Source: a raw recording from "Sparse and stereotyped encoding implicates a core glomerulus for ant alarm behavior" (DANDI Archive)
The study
The authors image odour-evoked calcium signals in the antennal lobes of living clonal raider ants (Ooceraea biroi), giving alarm pheromones, general odorants or paraffin oil (negative control). They ask how alarm pheromones are represented across glomeruli and how alike this is between individuals.

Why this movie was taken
It is one recording of many, from the bilateral imaging experiment, and was not chosen for what it shows. A 91-day-old adult worker (ie1-DsRed, ObirOrco-QF2, 15xQUAS-GCaMP6s) expresses GCaMP6s in olfactory sensory neurons; a glomerulus brightens as calcium rises in their axons. The alarm pheromone 4-methyl-3-hexanol (48%) is given from 2.3 to 7.3 s. Both lobes are in view, one above the other; right is anterior, though the picture may be mirrored. Left panel: fluorescence, dim planes brightened. Right panel: largest dF/F among the planes against the first two volumes, black 0% or less to white +339%; falls are not shown, and movement or depth drift can cause speckle, patches or bright edges. Maximum projection of 8 of 33 planes (35-140 µm deep, 15 µm apart), so depth is lost; sideways shifts cancelled, bleaching not corrected. 40 frames, about 1.2 s apart, 0-47.18 s; 0.77 µm per pixel.

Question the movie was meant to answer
Does fluorescence in either antennal lobe change around the odour stimulus, and if so where, when and for how long?

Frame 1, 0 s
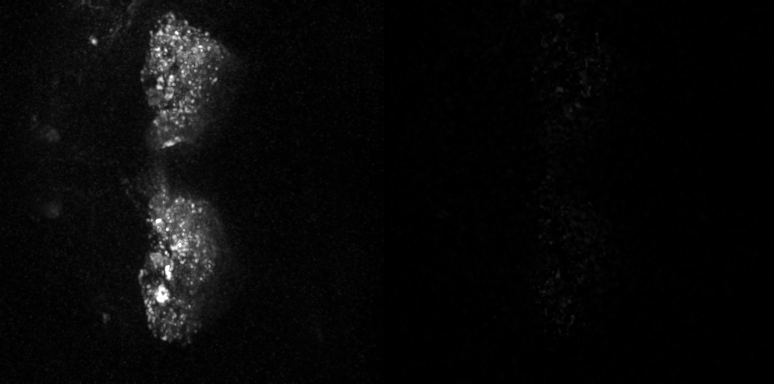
The paired antennal lobes of this ant are the first relay for smell. Olfactory sensory neurons in each antenna send axons to the lobe, where, as known from other work, neurons sharing an odorant receptor generally converge on one glomerulus; clonal raider ants have roughly 500. Odorants open receptor-Orco cation channels, the neurons fire, and calcium enters their terminals, driving transmitter release onto projection neurons and local interneurons. Only the Orco-expressing sensory neurons carry GCaMP6s here, so the signal reports input to the lobe, not the processed output. The experiment asks which glomeruli 4-methyl-3-hexanol recruits, and whether the two lobes match.

The sensory axons are now at rest, before odour onset at 2.3 s. Both lobes already glow with a dense, punctate texture, probably axon terminals and fine neuropil, while brighter patches lie toward the posterior side, most obviously in one lobe. These patches may hold more indicator or denser axons, or have higher resting calcium; static brightness cannot separate these. The dF/F map is almost dark, with only faint speckle over both lobes. Since this volume forms part of the baseline, that darkness is expected and does not by itself prove that the neurons are silent.

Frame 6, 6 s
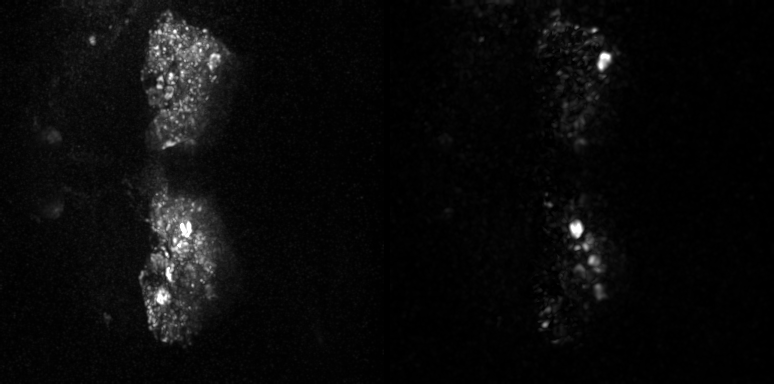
Sensory neurons tuned to 4-methyl-3-hexanol are now driving calcium into their terminals in a few glomeruli, while most of each lobe stays near baseline. Through about 4 s the map holds only flickering speckle. By 5 s compact, glomerulus-sized patches appear in both lobes, and by 6 s, with odour still on, they are much stronger. The lag of one to two volumes probably combines odour delivery to the antennae with the slow rise of GCaMP6s.

One lobe has a single dominant glomerulus at its anterior, lateral margin. The other has its strongest nearer the midline, with several weaker ones running laterally along its anterior side. The dominant spots are therefore not mirror images; tilt, sampled depth, or unequal odour access or indicator level could explain this without different receptor wiring.

The bright resting patches on the posterior side barely change in dF/F, so high resting fluorescence does not mark the responding glomeruli. Confined patches in both lobes argue against movement as the cause.

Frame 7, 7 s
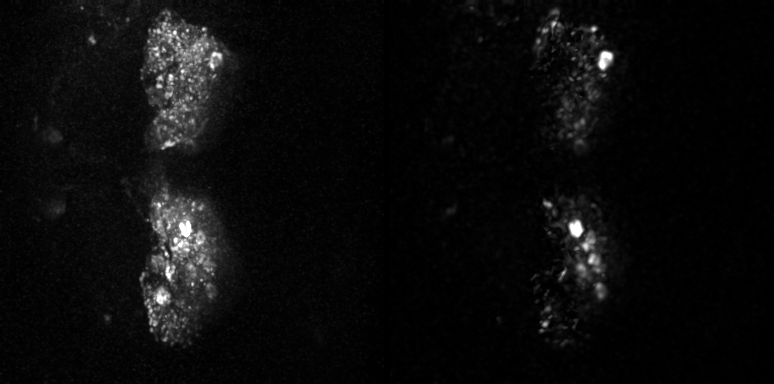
The sensory axons are still loading calcium near the end of the odour pulse, and the response is deepening in the same glomeruli rather than moving to new ones. The dominant glomerulus in each lobe stays at or near the top of the dF/F scale and looks slightly larger, so any further rise there is hard to read. In the lobe with several responders, the weaker glomeruli along the anterior side climb strongly, by a third to a half or more within one volume, and one roughly doubles. Continued receptor drive, with GCaMP6s summing calcium faster than it is cleared, would explain this; the weaker inputs may come from receptors with lower affinity for this pheromone.

A few faint, rounded patches also rise in the anterior, medial part of the first lobe, already detectable at 6 s, and are probably weak odour input. A small spot at the second lobe's medial posterior margin more than doubles. Around them, mottling and thin streaks along the posterior and lateral margins come with outward shifts of both lobes' outer edges of about 1 µm, present since 6 s, so the brain has moved. I would not count those streaks as recruited glomeruli. The compact responders keep their places and shapes, so movement explains them poorly.

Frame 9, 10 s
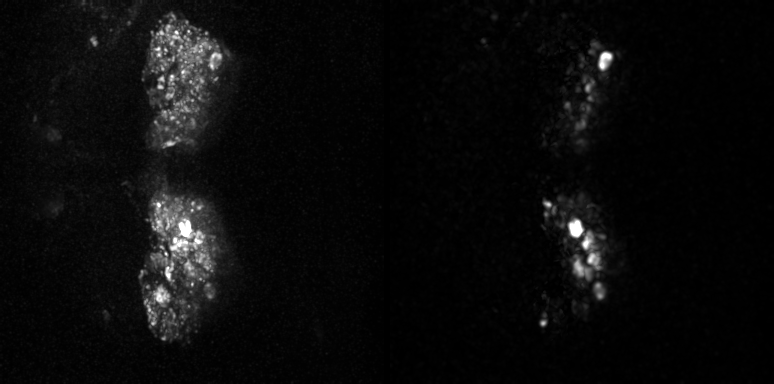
The sensory terminals still hold high calcium about 2.4 s after the odour command ended at 7.3 s. The dominant glomerulus in each lobe remains near the top of the scale, while the weaker responders along the anterior side of the second lobe become brighter and better defined, including the most lateral one. Odour lingering in the airstream or sensilla, continued firing and slow GCaMP6s decay could all contribute. Rising weaker inputs suggest that indicator decay alone is not enough.

As the brain settles back to its baseline position, the streaks and much of the mottling fade. In the first lobe this leaves the faint, compact patches medial to its dominant glomerulus standing in place, which supports weak odour input there. Both lobes may therefore share one strong input plus weaker anterior ones. Two small spots at the second lobe's posterior margin also persist, and the medial one keeps brightening, from about 120% to 155%, while the displacement disappears. A depth offset should have faded with the movement, so these spots are probably odour-driven too; the same places barely rise in this ant's paraffin-oil trial.

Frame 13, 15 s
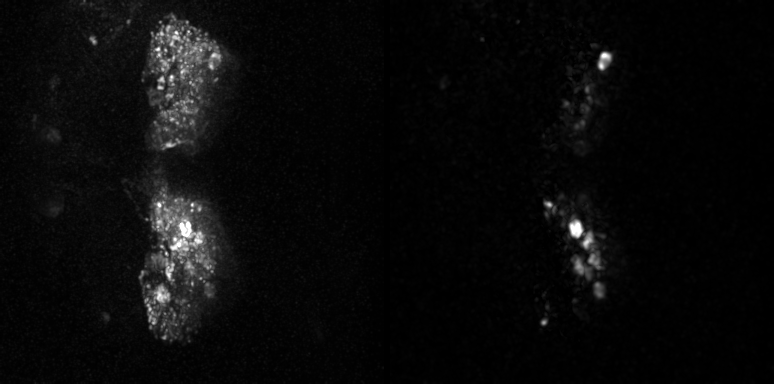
The sensory terminals are now clearing calcium, but slowly, and about 7 s after the odour command ended the same glomeruli are still active. The weaker anterior responders in both lobes fade gradually, one in the middle of the second lobe's chain losing about 40% of its peak while others lose about a fifth, and the first lobe's dominant glomerulus drops visibly. The second lobe's dominant glomerulus stays near the top of the dF/F scale, so its early decline may be hidden. No new glomeruli join.

GCaMP6s usually decays within a few seconds, so such a long tail probably also reflects lingering odour, continued firing or slow calcium extrusion from heavily loaded terminals. Bleaching is a poor explanation for the fall, because the surrounding neuropil dims by only a few per cent.

The small posterior spots in the second lobe reach their maximum in step with the anterior responders and now begin to fall with them, while the brain lies close to its baseline position. A lasting depth offset would not follow that time course, so I read them as further odour input, though too small here to tell whether each is a whole glomerulus or the edge of one.

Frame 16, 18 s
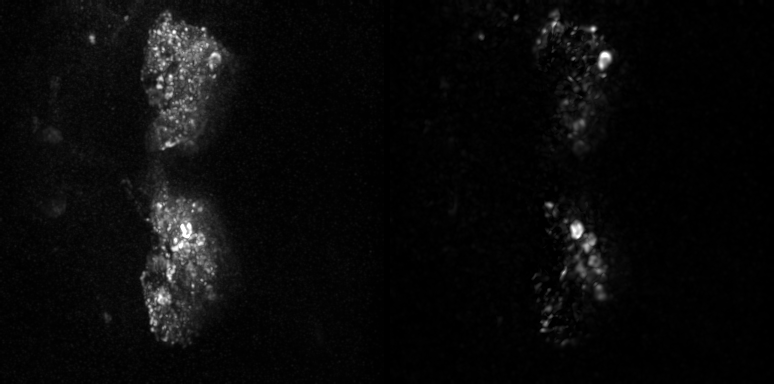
The sensory terminals keep clearing calcium, and in the second lobe strong and weak inputs fall almost together. The dominant glomerulus comes off the top of the scale enough to show internal structure, and it and most of the anterior chain, including its lateral end, each lose about a fifth of their dF/F since 15 s; one chain member falls faster. The first lobe's dominant glomerulus does not fall over this interval and is still strongly raised, near 210%, more than 10 s after the odour command ended. Prolonged drive by residual odour, or slow extrusion from loaded axons, would fit this tail; displacement may also be holding up the first lobe's value.

From 17 s, fine speckle and streaks appear along the lateral parts of both lobes. Their outer edges have shifted by roughly 1 µm in opposite directions, away from the midline, so the brain has deformed or tilted in a way sideways alignment cannot cancel. I read this as movement, not a second wave of input. The second lobe's lateral posterior spot is now surrounded by these streaks but continues its slow decline through them, as odour-driven calcium would; the medial one stays distinct and fades faster.

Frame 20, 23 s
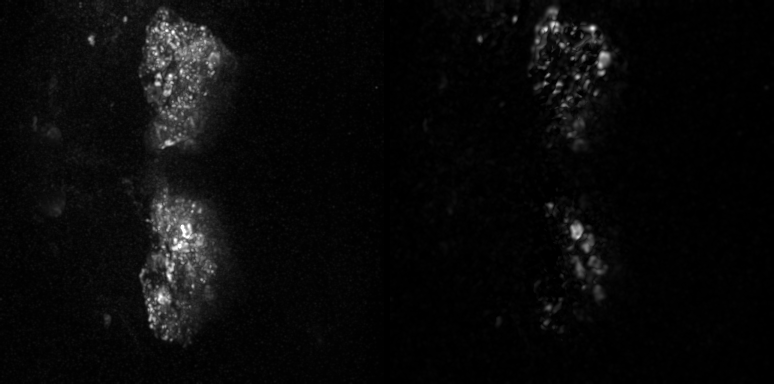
The sensory terminals are clearing calcium at a similar relative rate in strong and weak glomeruli, about 11 to 16 s after the odour command ended. The first lobe's dominant glomerulus falls by about a third, from near 210% to 140% dF/F, and its fluorescence patch dims toward the surrounding neuropil. The second lobe's dominant glomerulus also loses about a third, and most of its anterior chain, including the most lateral member, loses slightly more. The glomeruli are therefore keeping roughly their relative strengths as they fade. A shared proportional decline fits a common cause, such as odour leaving the antennae or similar calcium extrusion in all the axons, better than the strongest receptors alone being held on by residual odour.

Short, similarly oriented streaks meanwhile spread across the first lobe's lateral and central neuropil as those in the second lobe diminish. They fit bright puncta displaced from their baseline positions by uneven brain movement better than new input. That movement could disturb the first lobe's readings, although its faint medial patches persist in place.

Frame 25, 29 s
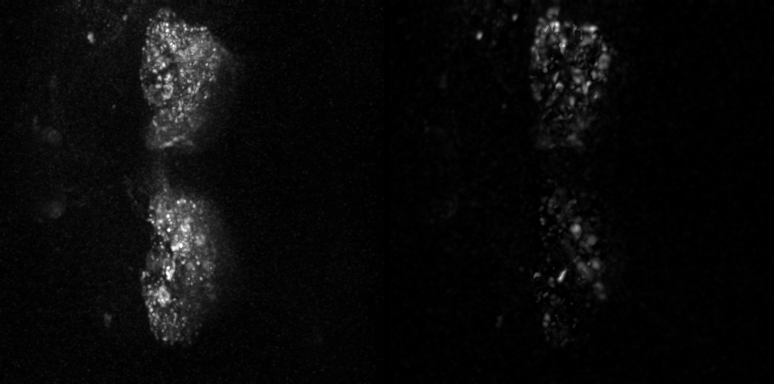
The sensory terminals continue to clear calcium, and both strong and weak glomeruli keep fading, more than 21 s after the odour command ended. Each lobe's dominant glomerulus loses another 40-45% of its dF/F between 23 and 29 s, ending near 85%, and the two brighter members of the second lobe's chain lose about as much. The second lobe's dominant glomerulus is still its brightest responder, though the gap to its nearest neighbour has narrowed; the faintest chain members fall less clearly, perhaps because mottling now adds to them. The first lobe's dominant glomerulus sinks into the surrounding mottling. Probably drive has largely ended and extrusion is emptying the axons.

Mottling through both lobes strengthens at 25 s and again at 28-29 s, but the second lobe's dominant glomerulus declines smoothly through these episodes, so its fall is mostly real clearance. The second lobe's medial posterior spot flickers with the movement on top of its own decay. A slim streak farther lateral, behind the chain and beside a bundle that is bright at rest, flares at 25 and 29 s; that is displaced axons, not input. The first lobe's widespread streaks do not form glomerulus-sized patches, so I see no convincing new recruitment.

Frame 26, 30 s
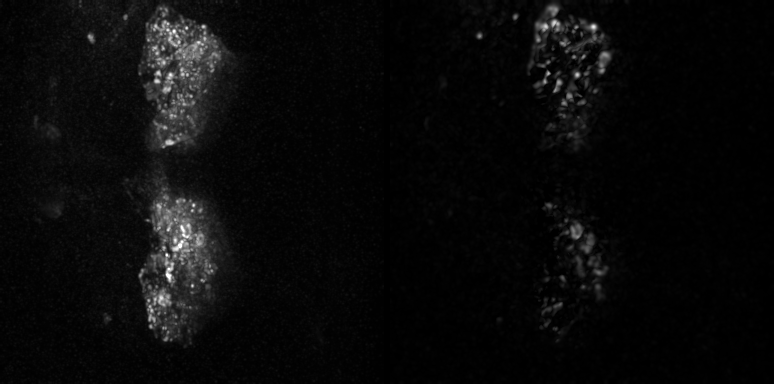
The sensory terminals of the responding glomeruli still hold residual calcium about 23 s after the odour command ended, and the last second brings movement rather than a change in input. In the second lobe the dominant glomerulus and its anterior chain stay in place at moderate dF/F. The dominant one now looks like a ring with a darker centre, probably because displaced puncta no longer match their baseline positions, although uneven axon density within the glomerulus could contribute.

The second lobe's bright streak behind the chain, beside the bundle that is bright at rest, has nearly vanished within one volume, too fast for ordinary GCaMP6s decay, which confirms it as displacement. The separate medial posterior spot is still there and faintly brighter. New parallel streaks appear at the second lobe's lateral end, the first lobe's mottling is rearranged, and both outer edges shift about 1 µm or less away from the midline, as at 17 s. The first lobe's dominant glomerulus, at its anterior lateral margin, stands out more clearly from the mottling in its original place, so it holds residual odour-evoked calcium rather than renewed input.

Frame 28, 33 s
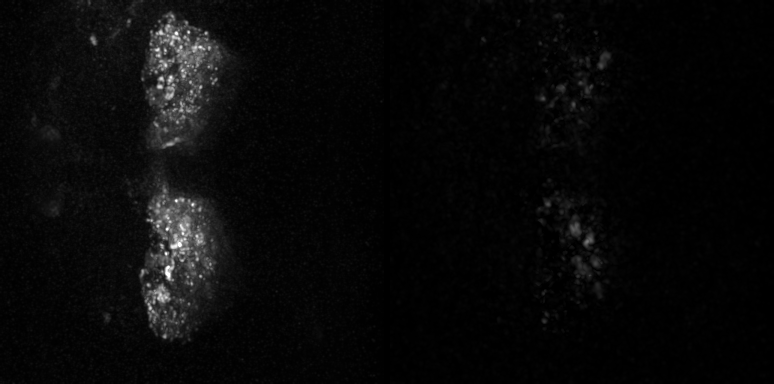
The sensory terminals of the responding glomeruli still hold a little calcium, about 25 s after the odour command ended, and the brain's return toward its baseline position now exposes that remainder. The first lobe's widespread mottling weakens by 31 s and is mostly gone by 33 s, while the second lobe's lateral streaks flare at 31 s and then vanish. Both outer edges draw back toward the midline, so the mottling reported through 30 s was mostly displaced puncta rather than input.

The second lobe's dominant glomerulus and anterior chain persist, with its nearest neighbour now about as bright, and the medial posterior spot remains with them. The dominant one loses its ring outline, which supports displacement over uneven axon density. The first lobe's dominant glomerulus also stays in place, but its dF/F halves, from about 93% to 44%, in the single volume in which the brain moves back. Calcium clearance had been much slower, so displacement had probably been inflating its late value. Slow extrusion or lingering odour could sustain what is left. Faint new speckle near the second lobe's midline forms no clear glomerulus.

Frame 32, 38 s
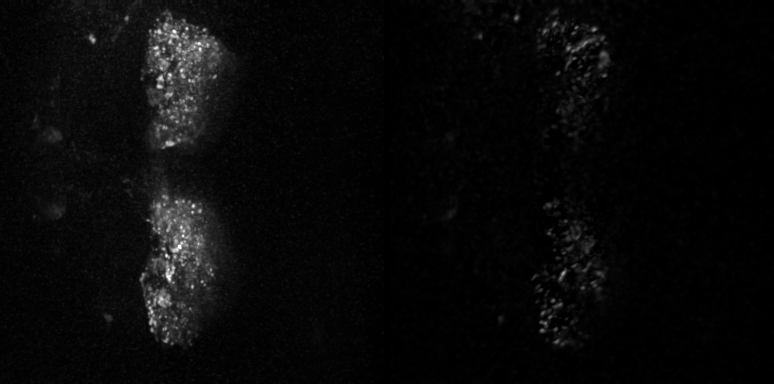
The sensory terminals of the strongest glomeruli still hold a small calcium load about 30 s after the odour command ended, and it drains slowly. At 34 s, when most mottling clears, the first lobe's dominant glomerulus and the second lobe's with its neighbour stand out almost alone, apart from the small medial posterior spot. Through 36 s the first lobe's dominant glomerulus holds near 45% while the second lobe's pair drops by roughly a third or more from 33 s, which fits slow extrusion or a trace of odour still binding sensitive receptors.

Small patches in the first lobe's central and posterior neuropil vanish at 34 s and return by 36 s, too fast for ordinary GCaMP6s decay, so displacement explains them best. The weak medial responders nearest the midline instead sink steadily toward baseline, as emptying axons would.

At 38 s, within one volume, streaks cover both lobes as the second lobe's outer edge moves laterally by about 2.5 µm, and faint structures behind the lobes also appear in dF/F. This is another brain movement, perhaps driven by muscle or haemolymph pressure, not renewed input. The second lobe's pair is broken up by the streaks, so its apparent drop there cannot be read as clearance.

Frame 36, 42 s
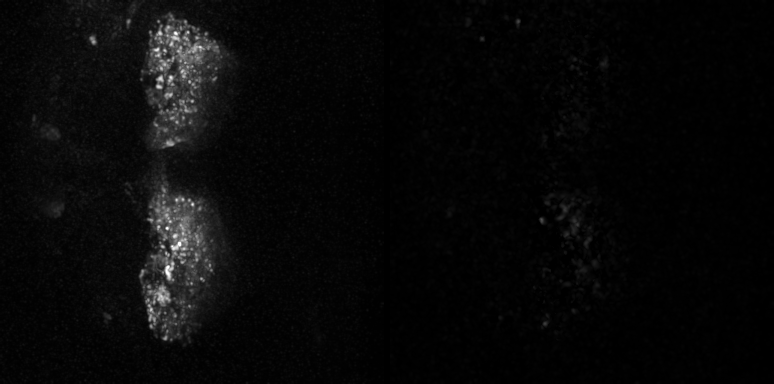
The sensory terminals have now emptied almost all their odour-evoked calcium, about 35 s after the odour command ended, and the brain's return toward its baseline position makes this readable. The movement that began at 38 s lasts through 40 s, with streaks over both lobes and arc-like edges on the structures behind them. All of these collapse together by 41 s as the second lobe's outer edge draws back toward the midline. Calcium clearance would not end so abruptly in unrelated structures, so this supports displacement.

The second lobe's brightest central spot, which flares at 39-40 s and vanishes by 41 s, coincides with a patch that is bright at rest, so it is also best read as displaced axons, not fresh input.

What remains is a barely raised patch at the first lobe's anterior margin and faint mottling around the second lobe's former responders. Slow extrusion could explain this residue, although uncorrected bleaching may hide some of it. Faint speckle toward the second lobe's midline forms no new glomerulus.

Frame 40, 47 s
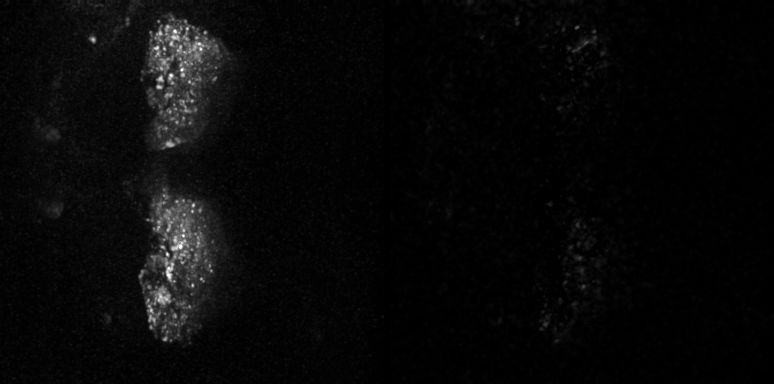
The sensory terminals are now close to their resting calcium level, about 40 s after the odour command ended, and neither lobe shows renewed input. Mottling rises slightly in both lobes at 44 s and subsides by 46 s, while a short streak appears at the first lobe's lateral end at 46-47 s. These changes do not form glomerulus-sized patches, so small displacements of axonal puncta explain them best. The first lobe's anterior patch no longer stands out, and only faint, scattered signal remains around the second lobe's former responders. That signal could be the last residual calcium or imperfect overlap with baseline; uncorrected bleaching could make recovery look more complete than it is.

Overall, 4-methyl-3-hexanol drove a sparse set of glomeruli in both lobes, beginning during the odour and outlasting it by tens of seconds. The axons' resting texture survives, so they show no obvious lasting change. One trial cannot separate lingering odour from continued firing or slow calcium extrusion, nor settle whether the two lobes' responders correspond.

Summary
Odorants open receptor-Orco channels in antennal sensory neurons, whose axons carry the signal to glomeruli in the antennal lobes. Calcium entering their terminals brightens GCaMP6s, so the movie reports input to the lobe. Before the odour both lobes were near baseline. By 5-6 s, during the 2.3-7.3 s pulse, one strong and several weaker glomeruli brightened in the second lobe, and one strong glomerulus with faint medial companions in the first. The strongest neared the top of the scale through 10 s, while weaker inputs were still growing. Small spots at the second lobe's posterior margin rose and fell with them. Calcium then drained slowly: both dominant glomeruli fell to half their recorded peak by about 23-25 s and most weaker ones by 18-22 s, after which strong and weak faded at similar relative rates, with time constants mostly of 12-16 s. Faint patches remained at 33-36 s, and little stood out by 47 s. Brain movements, at 6-8, 17-31 and 38-40 s, added streaks that did not form new glomeruli. Lingering odour, continued firing and slow extrusion could all explain the tail.

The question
Yes: fluorescence rises in both lobes, in a sparse set of mostly anterior glomeruli. In the first lobe the strongest lies at the anterior lateral margin; in the second it lies nearer the midline, with a chain running laterally. The rise is visible by 5 s, strong at 6-10 s, about half its peak in the dominant glomeruli at 23-25 s, and weak but recognisable at 33-36 s. The movie answers clearly whether, when and broadly where; frames at 0, 6, 10 and 33 s show it best. In this ant's paraffin-oil trial neither dominant glomerulus responds (at most about 22% dF/F, against about 300% here), while a second trial with the same pheromone recruits both again, so the response is to the odour rather than to the air pulse. Duration is only partly answered, because movement and a 10-15% dimming of the neuropil blur the end. Merged depths prevent firm glomerular identification.

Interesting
1. The lobes' dominant glomeruli are not mirror images, yet the responders may be. The first lobe's dominant glomerulus mirrors roughly onto the lateral, weaker end of the second lobe's chain, and the second lobe's dominant onto the first lobe's weak medial patches. The two lobes may thus share glomeruli but rank them oppositely, and this ant's second trial repeats that ranking. Tilt, planes 15 µm apart that miss a glomerulus's centre, unequal antennal exposure or individual wiring could explain it. I am sure of the asymmetry in this projection, unsure of the pairing and cause. Full-depth registration and stimulating each antenna alone would test it.

2. Weaker anterior inputs in the second lobe kept growing after the odour command ended, at 7-10 s. The first lobe's dominant glomerulus also peaked only at 8.5 s, and clipping hides the second's, so the late rise may be general. Odour may linger, or the weaker inputs may need more odour. I am sure of the rise, less of its meaning. A concentration series, with odour at the antenna measured by photoionisation detector, would separate these.

3. Movement was not rhythmic: the lobes' outer edges moved apart at 6-8 s, for most of 17-31 s and at 38-40 s. The first episode fell within the odour and just after it. The same ant's second pheromone trial shows a similar outward shift at 6-7 s, and its paraffin trial only a smaller, inward one. An alarm-like muscle or haemolymph response is a guess from three trials. Faster imaging of DsRed, if bright enough, with video of the body, over repeated odour and paraffin trials would test it.

